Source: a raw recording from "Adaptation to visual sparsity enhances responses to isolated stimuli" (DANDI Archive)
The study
The authors ask whether and how neurons of the Drosophila motion-vision pathways change their responses with stimulus sparsity, that is, whether light and dark contrast changes are rare and isolated or dense. The optic lobe is built of repeating columns serving neighbouring points of the visual field, and splits signals into ON (brightening) and OFF (darkening) pathways.

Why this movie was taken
It is one of many recordings of targeted cell types made during visual stimulation; it was not chosen for what it shows. L5 lamina neurons (ON pathway) express GCaMP6f (brighter = more calcium; listed genotype w+; UASGC6f_R21A05AD; R31H09DBD_+) in a living, head-fixed female, 2-7 days old. One optic-lobe plane, 930 nm excitation. Top: fluorescence. Bottom: difference from each pixel's clip median (grey none, white brighter, black dimmer). The clip is one minute, starting 7.2 min into 15 min; clip time runs 0-59.69 s, 195 frames, each averaging 4 raw frames (about 0.31 s at the stated 13 frames/s; the file also carries a conflicting rate of 3), so faster changes are blurred. Background was subtracted and images smoothed; motion and bleaching were not further corrected. Speckle is photon noise; paired black and white edges may be tissue motion, faint stripes stray stimulus light. Stimulus identity and times, scale and orientation are not recorded.

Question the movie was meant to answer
Does calcium in L5 neurons change during visual stimulation, and if so when, where and in which direction?

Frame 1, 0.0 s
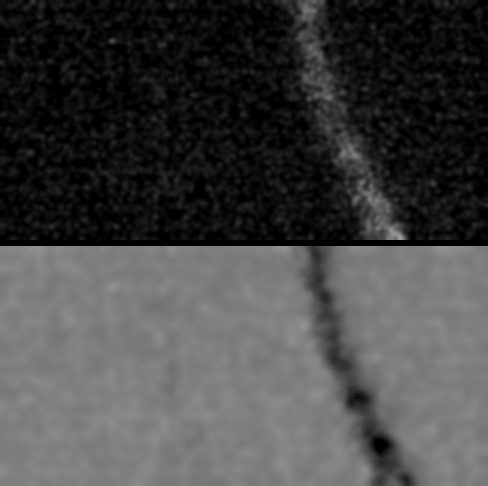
L5 is a lamina neuron with one copy per column, and its axon runs into the medulla, where L5 arbors are known to spread in layers M1/M2 and M5. Neighbouring arbors tile each layer, so the slanting band is probably one such layer cut across many columns, though which one cannot be told here. In other work, L1 hyperpolarizes when light increases [PMC8967382]. L1 releases glutamate, which inhibits its ON-pathway targets through chloride channels, with GABA inhibition also shaping ON responses [PMC6845231], so brightening relieves that inhibition. L5 gets strong L1 input and is thought to be excited this way, passing acetylcholine to medulla neurons that feed motion detection. GCaMP6f reports the resulting calcium, and the experiment asks how that response depends on whether contrast changes are rare or dense.

At this moment L5 calcium appears low. The arbors still fluoresce, yet every part of the band carries only about half its clip-median signal. So broad a deficit suits many columns being at a trough together, perhaps during darkness or a stimulus pause. The deepest dark spots mark ordinarily bright arbors, which lose most in absolute terms for the same proportional fall, so they do not show stronger responses. A sideways shift puts the deficit toward one flank but cannot lower the total across the band. Defocus could, and one frame cannot exclude it.

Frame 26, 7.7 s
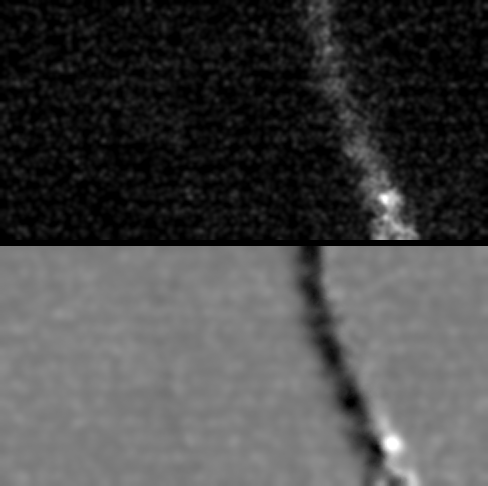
L5 calcium probably rises across the layer at about 2.5-2.8 s. The band is dimmest at 2.2 s, then its total signal grows by roughly three quarters within one frame. It stays up, with dips, until about 6.5 s and sinks again by 7.1 s. Summing across the band removes sideways displacement, so a shift cannot produce this. A shared rise would suit L1 inhibition being relieved by brightening, but the stimulus is unknown, and movement along the layer accompanies the onset, so a focus change is not excluded.

By 7.7 s the columns differ. Those nearest the band's end carry about half as much again as at 7.1 s, while the rest of the layer stays low. That is expected if only their points in visual space brighten. They were also bright at 5.2 s, but then most other columns were raised too.

The tissue has moved sideways by 7.7 s, which gives the deficit its one-sided look. The total across most of the band is low as well, so the dimness is mostly real rather than displacement. Movement in depth confined to this end of the layer remains a possible cause of its brightening.

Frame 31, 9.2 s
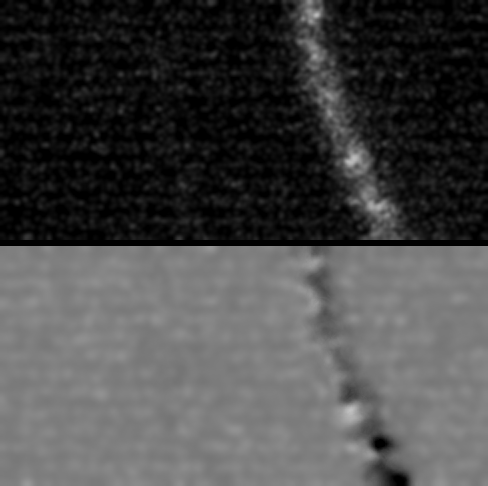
L5 calcium probably falls in the columns at the band's end, then rises across the rest of the layer. From 7.7 to 8.6 s the end columns lose about a third of their signal while the others stay low and hardly change. The tissue slides back sideways over the same second, but the loss remains when signal is summed across the band, so displacement does not explain it. A fade over several tenths of a second is compatible with GCaMP6f decaying after a brief calcium rise; in another fly's L5 recording, clear pulses halve in about 0.4 s. Drift out of focus at this end alone could mimic it.

Between 8.6 and 9.2 s most columns brighten by more than half, whereas the end columns barely gain. The tissue shifts sideways again from 8.6 s, but the total across the band rises, so this is more than arbors changing place. Relief of L1 inhibition across those columns could do it, with the end columns, which had just been active, receiving different contrast.

The mid-band bright spot paired with a dark one is mainly an ordinarily bright arbor displaced along the layer.

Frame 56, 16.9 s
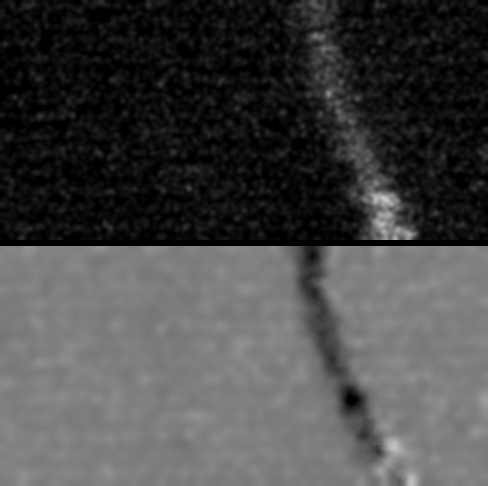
L5 calcium rises briefly several times here without a lasting change. Two rises involve the whole layer, at 10.2 and 13.8 s. At 13.8 s nearly every column beyond the end group carries about twice its 12.3-12.9 s signal while the layer lies on its usual line, and most of the gain is gone by 14.8 s. A pulse of about a second suits transient relief of L1 inhibition across many columns followed by GCaMP6f decay, though motion in depth is not excluded.

The columns near the band's end also act on their own. They brighten ahead of the others at 9.8 s and at 12.6 s, when their signal nearly doubles within one frame while the rest of the layer is unchanged. They brighten almost alone again at 15.1 and 16.9 s. Because the total across the band changes there, sideways displacement is not the cause. Their points in visual space may have received different contrast, with L1 inhibition relieved there first or only there.

With 7.7 s, these bouts come roughly two to three seconds apart, so the end columns may be receiving repeated input. The brain also moves, and a tilt of that end through focus could contribute.

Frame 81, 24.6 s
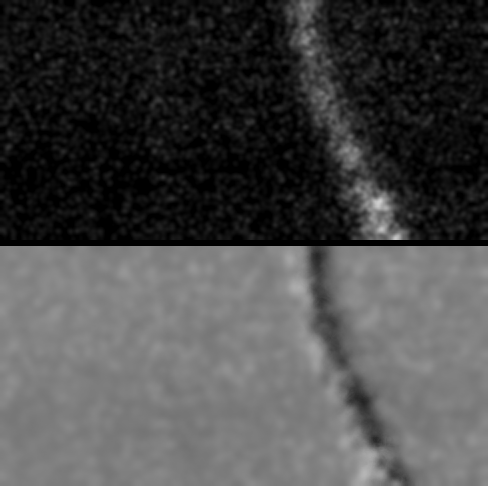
L5 calcium probably rises across the layer twice more, and may be starting a third rise at the end. At 18.2-18.8 s nearly all columns are low, including the end arbors that shone at 16.9 s. The layer brightens briefly at 19.1 s, then more fully at 20.0-20.9 s, when its total is about 1.7 times the 18.2-18.5 s level. It is low again by 21.8 s. Relief of L1 inhibition across many columns could produce such bouts of a second or less, as could refocusing.

At 20.9 s the alternating bright and dark spots are the same arbors carried along the layer, not neighbouring columns responding oppositely. At 22.5 s the end columns brighten almost alone, as at 15.1 and 16.9 s, while most others stay low through 24.3 s. This recurrence fits repeated contrast reaching only their part of visual space.

By 24.6 s the layer has moved sideways, leaving a dark flank and a fainter bright one. That pattern hides a real gain, because the total across the band is already nearly half above its 24.3 s level, with the end columns furthest ahead.

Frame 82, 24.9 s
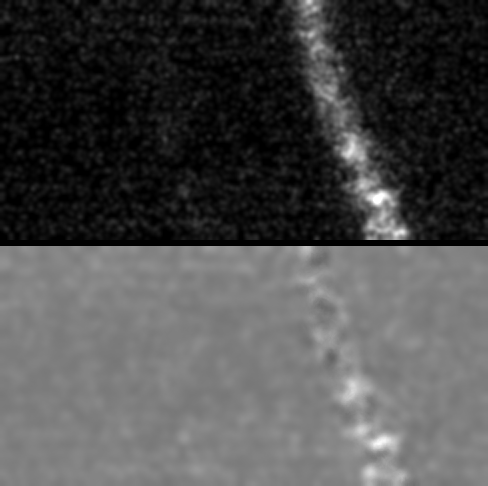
L5 calcium probably jumps across the whole layer. Its total signal grows by nearly 60% in this 0.3 s step and has more than doubled since 24.3 s, faster and further than the earlier shared bouts. The tissue moves back sideways at the same moment, but summing across the band removes that displacement, so it cannot supply the gain. Relief of L1 inhibition across many columns could act this quickly, and GCaMP6f can report it.

The end columns have already made their full step and the mid-band arbor most of it, while the other half is still catching up. This order would fit input reaching the end columns first, as in earlier bouts, though one-frame differences are weak evidence.

Refocusing is the main alternative. The arbors look crisper, but the band is no narrower than its average before the step, and the mid-band arbor stands out from its neighbours by about the usual proportion, so most of the crispness is simply more signal. The very faint strip beside the layer, perhaps the second L5 layer, lightens too. Whether the rise lasts is not yet known.

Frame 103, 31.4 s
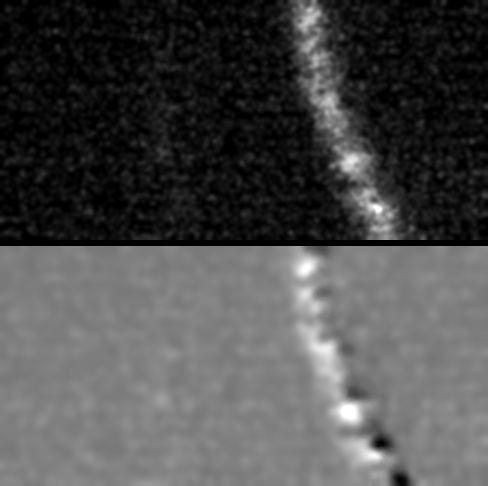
L5 calcium probably enters a raised state rather than making another brief response. By 25.5-25.8 s the half that lagged at 24.9 s has joined the mid-band and end arbors, and the layer's total is about 2.5 times its 23-24 s level. It remains well above that level through 31.4 s. GCaMP6f decays in about a second or less, so L5 would need sustained or rapidly repeated drive, for instance L1 inhibition held off by brighter or denser stimulation, or a change in the fly's own state.

From 29.2 to 30.2 s the layer falls to roughly two thirds of its peak. It looks near its clip median, yet still carries over one and a half times its earlier low, so drive falters rather than ends. It recovers by 30.8-31.1 s.

The arbor pattern and band width match those of the low period, and the faint neighbouring strip is also brighter, so a change of focus is a weaker explanation. At 28.3 s the layer slides along its length but stays bright. By 31.4 s it has shifted sideways and lengthwise, so the paired spots are displaced arbors, with a modest fall in the total.

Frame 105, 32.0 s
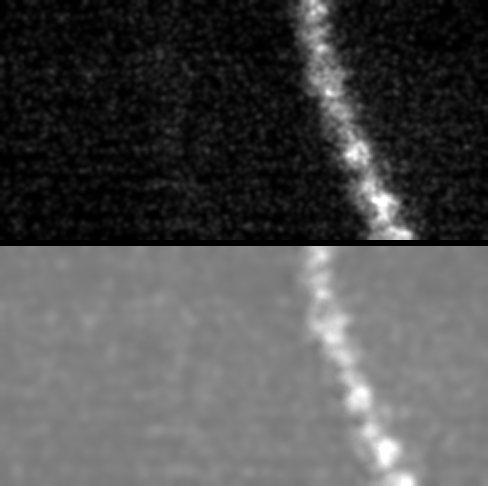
L5 calcium probably rises by about a fifth across the layer between 31.7 and 32.0 s, returning to the high level already seen at 31.1 s rather than starting a new response. At 31.7 s the paired bright and dark flanks are weaker than at 31.4 s, so that step is mostly the layer sliding back toward its usual line. By 32.0 s the dark flank is gone and nearly every column exceeds its median, most strongly in absolute terms at the ordinarily bright mid-band and end arbors.

The tissue settles back at the same time, but at 29.2 s the layer lay near its usual line yet stayed close to median, so in-plane position alone does not set this brightness. A brief lapse and return of the drive that keeps L5 raised, such as relief from L1 inhibition, could produce it within a frame. A different depth of focus remains possible for a change this small. The surrounding tissue also lightens slightly, perhaps from stray stimulus light or out-of-focus fluorescence, but much less than the arbors.

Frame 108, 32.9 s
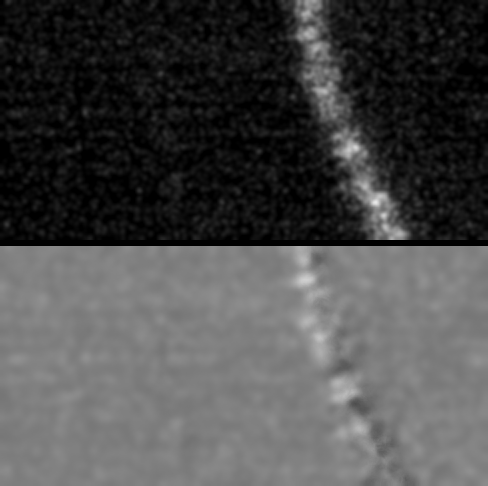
L5 calcium probably falls across the layer from 32.3 s, interrupting a raised stretch that had recovered by 30.8 s. Nearly all columns remain high at 32.3 s. By 32.6 s the layer has lost a little under a tenth of its total although it lies close to its 32.3 s position, and by 32.9 s more than a quarter. Such a fade over several tenths of a second fits GCaMP6f decaying once L5's drive weakens, for instance as L1 inhibition returns, but motion out of focus could look the same.

At 32.9 s the layer shifts sideways, so the paired bright and dark spots are mostly displaced arbors. The fall in the total across the band shows that the arbors are also dimmer. It is deepest near the band's end, where the dark side outweighs the bright one, while the other half keeps a modest bright flank. The layer as a whole still carries nearly twice its signal of 23-24 s.

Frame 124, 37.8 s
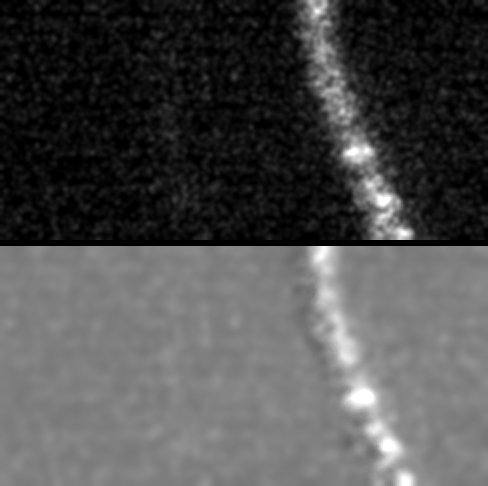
L5 calcium probably drops to a brief trough at 33.5 s, then returns to a raised level that holds through 37.8 s. At the trough the layer's total is about half its 32.3 s value, though still above its 23-24 s low. Between 33.8 and 34.2 s it regains half as much again within one frame, and it is fully high by 34.5 s. Later dips, at 35.4, 36.6 and 37.5 s, cost only about a fifth or less and last a frame or two, so L5's drive continues with small lapses.

Movement alone does not explain these levels. The layer is displaced along its length at the trough, but it is displaced as far at 36.9 s, when most columns are high. At 37.8 s it has shifted sideways again, yet the total across the band is near its maximum. Relief of L1 inhibition across these columns could produce the recovery, though motion in depth remains possible.

Apart from such interruptions, L5 has stayed well above its first-24-s level since the abrupt rise at 24.9 s. Bleaching would do the opposite, and slow focus drift would not switch within a second, so a sustained increase in drive is favoured.

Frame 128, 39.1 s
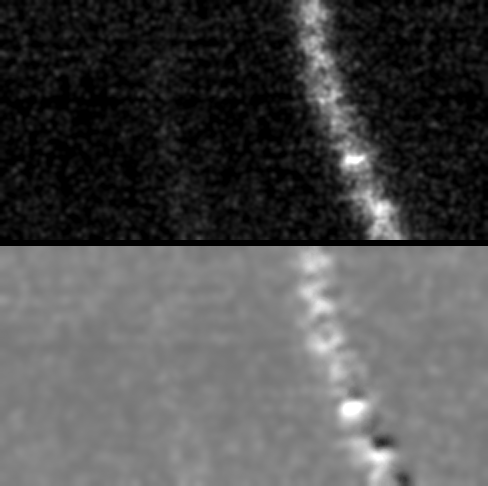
L5 calcium probably ripples within its raised state, falling by about a fifth and then partly recovering. At 38.2 s the layer has slid back to its usual line, yet nearly every column is still above its median with no dark flank, so the high level at 37.8 s was not just sideways displacement. The columns then dim together through 38.5 and 38.8 s while the layer moves only slightly sideways. GCaMP6f decay as L5's drive weakens would fit, perhaps with L1 inhibition returning. However, the mid-band arbor also loses its crisp outline, which leaves some loss of focus or motion during averaging possible.

By 39.1 s the layer has moved lengthwise toward the band's end, so the bright and dark pairs at the mid-band and end arbors are mostly displacement. The other half brightens without comparable dark partners, and the total across the band rises by about 15%, leaving a modest calcium rise or refocusing possible. Even at 38.8 s the layer carries about twice its signal before 24.3 s, so this ripple is small beside that earlier step.

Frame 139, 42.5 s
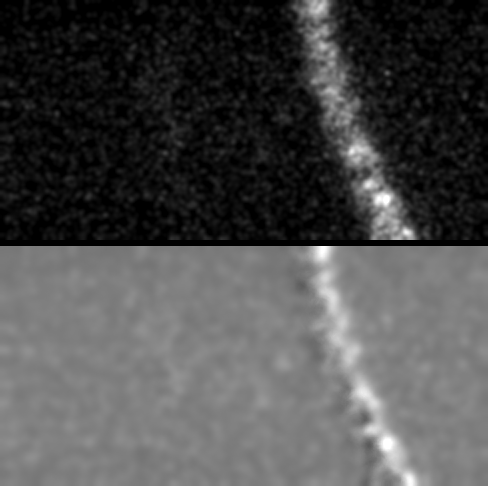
L5 calcium probably stays modestly raised across much of the layer, with a dip and a brief peak rather than a steady climb. The layer holds nearly the same place at 39.1, 39.7 and 41.2 s, with similar bright and dark pairs at the mid-band and end arbors, yet most columns are weaker at 39.7 s. By 40.3 s almost every column exceeds its median and the dark partners are gone, then many weaken within about 0.3 s. L1 inhibition relieved intermittently across these columns could do this, but the layer also moves, so focus may contribute.

By 42.5 s the layer has shifted sideways, leaving a continuous bright flank and a much fainter dark one. Displacement explains much of that pattern, though the imbalance leaves some net brightening. The mid-band arbor has meanwhile lost its compact peak while the end arbor is crisp, which suits a change of depth better than one shared calcium change.

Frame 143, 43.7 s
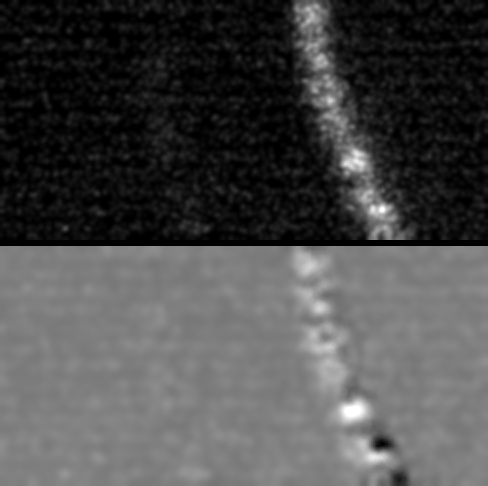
L5 calcium probably stays raised in most columns through 43.4 s, then falls modestly at 43.7 s as the tissue moves. Up to 43.1 s the layer keeps nearly the same sideways position, while its dark flank fades and the bright flank persists. This suggests net brightening rather than displacement alone. The mid-band arbor also regains its compact peak, which may reflect refocusing, though relief of L1 inhibition in that column could add to it.

At 43.4 s the layer slides back across its usual line and the pattern of excess becomes patchy. The total across the band is unchanged, however, so this step is displacement, not decay.

At 43.7 s the layer has moved lengthwise toward the band's end, much as at 39.1 s, so the end arbor's dark and bright pair is mostly displacement. The layer's total drops by about 15%, most near the band's end. L5's drive may have weakened briefly, or the tilted tissue may have moved unevenly through focus; the fall coincides with movement, so the cause is uncertain.

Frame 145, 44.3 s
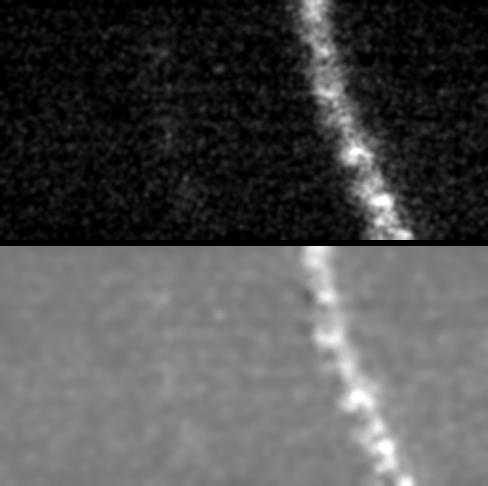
L5 calcium probably rises across nearly the whole layer between 44.0 and 44.3 s, but the tissue returns to position in the same step. At 44.0 s the sequence is mixed: the mid-band arbor loses its compact peak while the end arbor's dark spot shrinks, so the layer is still moving. By 44.3 s it has slid back along its length, almost every column exceeds its median, and only faint dark patches remain on one flank. The total across the band rises by about a sixth, which in-plane displacement cannot supply.

Relief of L1 inhibition across many columns could act this fast. The band's true width hardly changes, and the mid-band arbor's contrast with its neighbours is only ordinary, so the narrower, crisper look of the excess comes largely from the layer lining up with its usual place. Some refocusing is still possible. The surroundings lighten much less than the arbors.

The end arbors recover as the layer slides back, so part of their deficit at 43.7 s was displacement.

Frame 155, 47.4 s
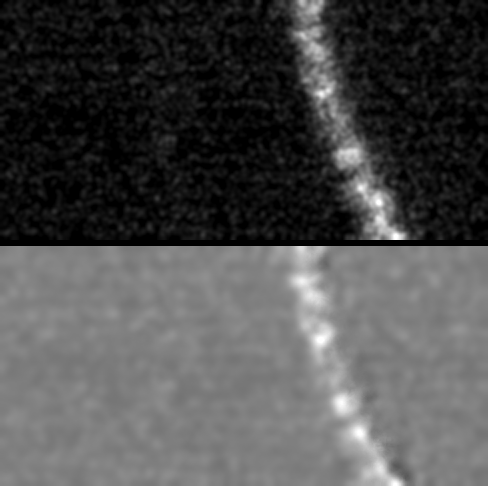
L5 calcium probably sags and recovers across the layer here, and steadier tissue makes this one of the better candidates for a small real change. From 44.3 to 46.8 s the mid-band arbor stays at nearly the same place, yet most columns weaken progressively to a low at 45.8-46.2 s, about a fifth below the 44.3 s level, then brighten through 46.5 and 46.8 s. The fall takes over a second, longer than GCaMP6f needs to follow an abrupt loss of drive, so L5's input may decline gradually or in repeated, weakening bouts as L1 inhibition returns. Slow motion in depth could also do this.

The decline is largely shared. At 45.8 s the half farther from the band's end looks faint beside the compact mid-band arbor, but that arbor is ordinarily brighter; in proportion both stand about equally above their medians, with the end columns slightly lower. There is therefore no sign that the two halves received different contrast.

By 47.4 s the layer has slid sideways, leaving a patchy dark flank strongest at the end arbors. The total across the band is undiminished, so L5 stays raised.

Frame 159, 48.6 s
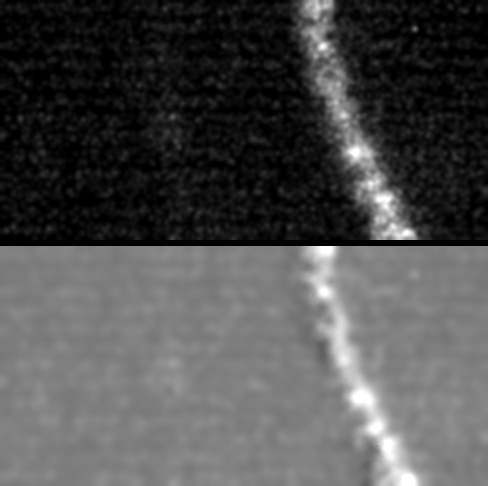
L5 calcium probably rises by about an eighth across the layer between 48.3 and 48.6 s, a fast shared ripple within its raised state. The mid-band and end arbors shift only slightly between these frames, yet almost every column brightens, including the half farther from the band's end. The faint dark flank at 48.6 s is too weak for sideways displacement to supply the gain. Relief of L1 inhibition across many columns could raise L5 calcium within one frame, although motion in depth remains possible for so small a change. Faint stripes cross the surroundings as in other frames, perhaps stray stimulus light, but the surroundings barely lighten, so such light adds little to the arbors.

The preceding fall is less certain. At 47.7 s the layer shifts sideways as its total drops by about 15%, leaving a long dark flank. At 48.0 s it returns toward its usual line and recovers most of the loss, then stays near there at 48.3 s. Position alone therefore does not fully restore its brightness, and L5 drive or focus probably stays slightly lower until the final step.

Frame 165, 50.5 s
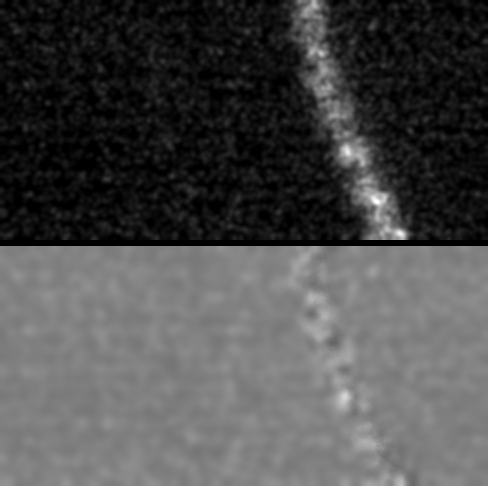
L5 calcium probably declines after the 48.6 s peak, recovers briefly, then settles lower, though still about twice its level before 24.3 s. The first loss is quick: almost every column weakens by 48.9 s, by about 13% overall, and slightly more by 49.2 s, while the mid-band arbor barely moves and no stronger dark flank appears. That arbor is still compact at 48.9 s, so loss of focus is a less obvious cause of the first step. A decline over several tenths of a second fits GCaMP6f decay as L5's drive weakens, perhaps as L1 inhibition returns.

The arbor blurs at 49.2 s, and by 49.5 s the layer has shifted slightly, so motion contributes more from then on. The rebound at 49.8 s, strongest at the mid-band arbor, could be another weak bout of drive or refocusing as the tissue partly returns. By 50.5 s the layer lies farther sideways and its small bright and dark patches are mostly displacement. It looks close to its clip median because that median lies well above the early low, not because L5 has returned to it.

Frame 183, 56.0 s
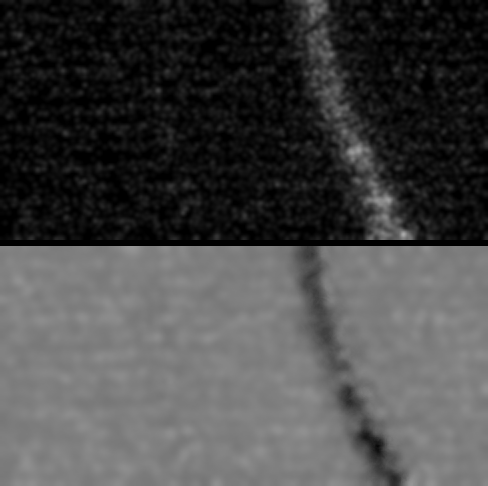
L5 calcium probably falls out of its raised state at the end of this interval, the first return to the early low since 24.9 s. Before that the layer rises again at 51.7 s and is high at 52.6 s. It then drops by about a third to 53.5 s and recovers fully by 54.5 s. A dark flank at 51.4 and 53.2 s marks sideways movement, but it nearly vanishes at 52.3 and 54.2 s while almost every column stays bright, so displacement cannot supply the rise.

From 54.5 s the whole layer fades without pause, through a patchy, near-median state at 55.1 s with the end arbors already low, to well under half its 54.5 s total at 56.0 s. About half the loss takes 0.6 s, a speed GCaMP6f could follow if sustained drive stopped. Darkening could cause this if L1 releases more glutamate and restores inhibition, lowering L5 calcium. The deficit looks one-sided at 56.0 s, but the total across the band has fallen and the band is no wider, so displacement is not the cause and defocus is a weaker one. The faint neighbouring strip fades as well.

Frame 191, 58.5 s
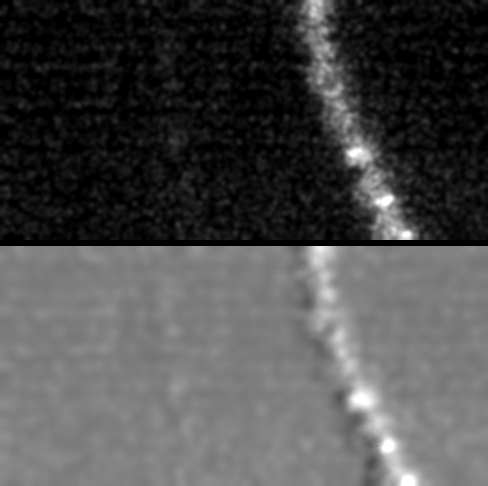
L5 calcium probably stays low for about a second, then recovers in steps toward its raised level. The trough persists from 56.0 to 56.9 s, although the layer shifts to the opposite side and lengthwise, leaving a faint bright flank. A deficit surviving both positions cannot be mainly sideways displacement, so lower calcium is the likelier cause, with defocus still possible.

The main recovery comes between 56.9 and 57.2 s, when the layer's total grows by about 60% within one frame. Most columns are then near their medians and the mid-band arbor slightly above its own, while the end arbors still lag at 57.5 s. The tissue moves back in the same step, but the total across the band does not depend on that; only refocusing could mimic it. Relief of L1 inhibition across many columns could act this fast, as at 24.9 s.

A smaller step follows. Between 58.2 and 58.5 s the layer moves only slightly, yet nearly every column brightens, by about a fifth overall, and their dark partners shrink. The end arbor also sharpens, so motion in depth or steadier tissue may contribute.

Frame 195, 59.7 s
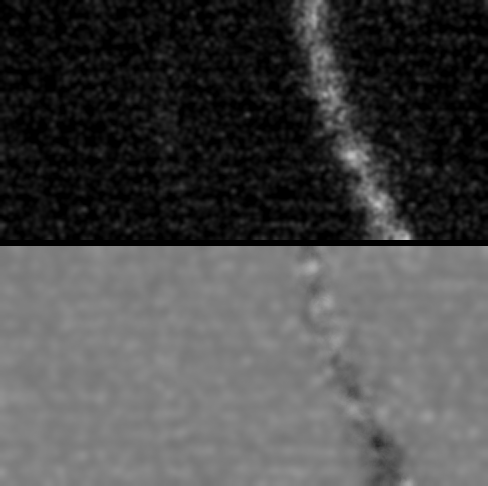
L5 calcium probably wavers after the 58.5 s peak and drops in the last frame. At 58.8 s the layer slides lengthwise away from the band's end, and the mid-band arbor's dark partner is mostly displacement. Most columns remain high, though the far half has begun to weaken. By 59.1 s that half is near median while the end columns are still raised; at 59.4 s the far half recovers and the end columns weaken.

The final loss is cleaner: the mid-band arbor holds nearly the same place from 59.4 to 59.7 s, yet the layer loses nearly 30% of its total, leaving a deficit from mid-band toward the end. GCaMP6f decay as L1 inhibition returns would fit. The mid-band arbor keeps its usual contrast with its neighbours, so defocus is not specifically favoured.

Overall, L5 calcium probably shows three things: brief pulses on a low level until 24.3 s, some confined to the end columns; a rapid step to about twice that level; and, after about 30 s, a fall to the early low at 56 s with partial recovery. Without stimulus times or a calcium-independent reference, this clip cannot assign these to visual stimuli or show how sparsity affects them.

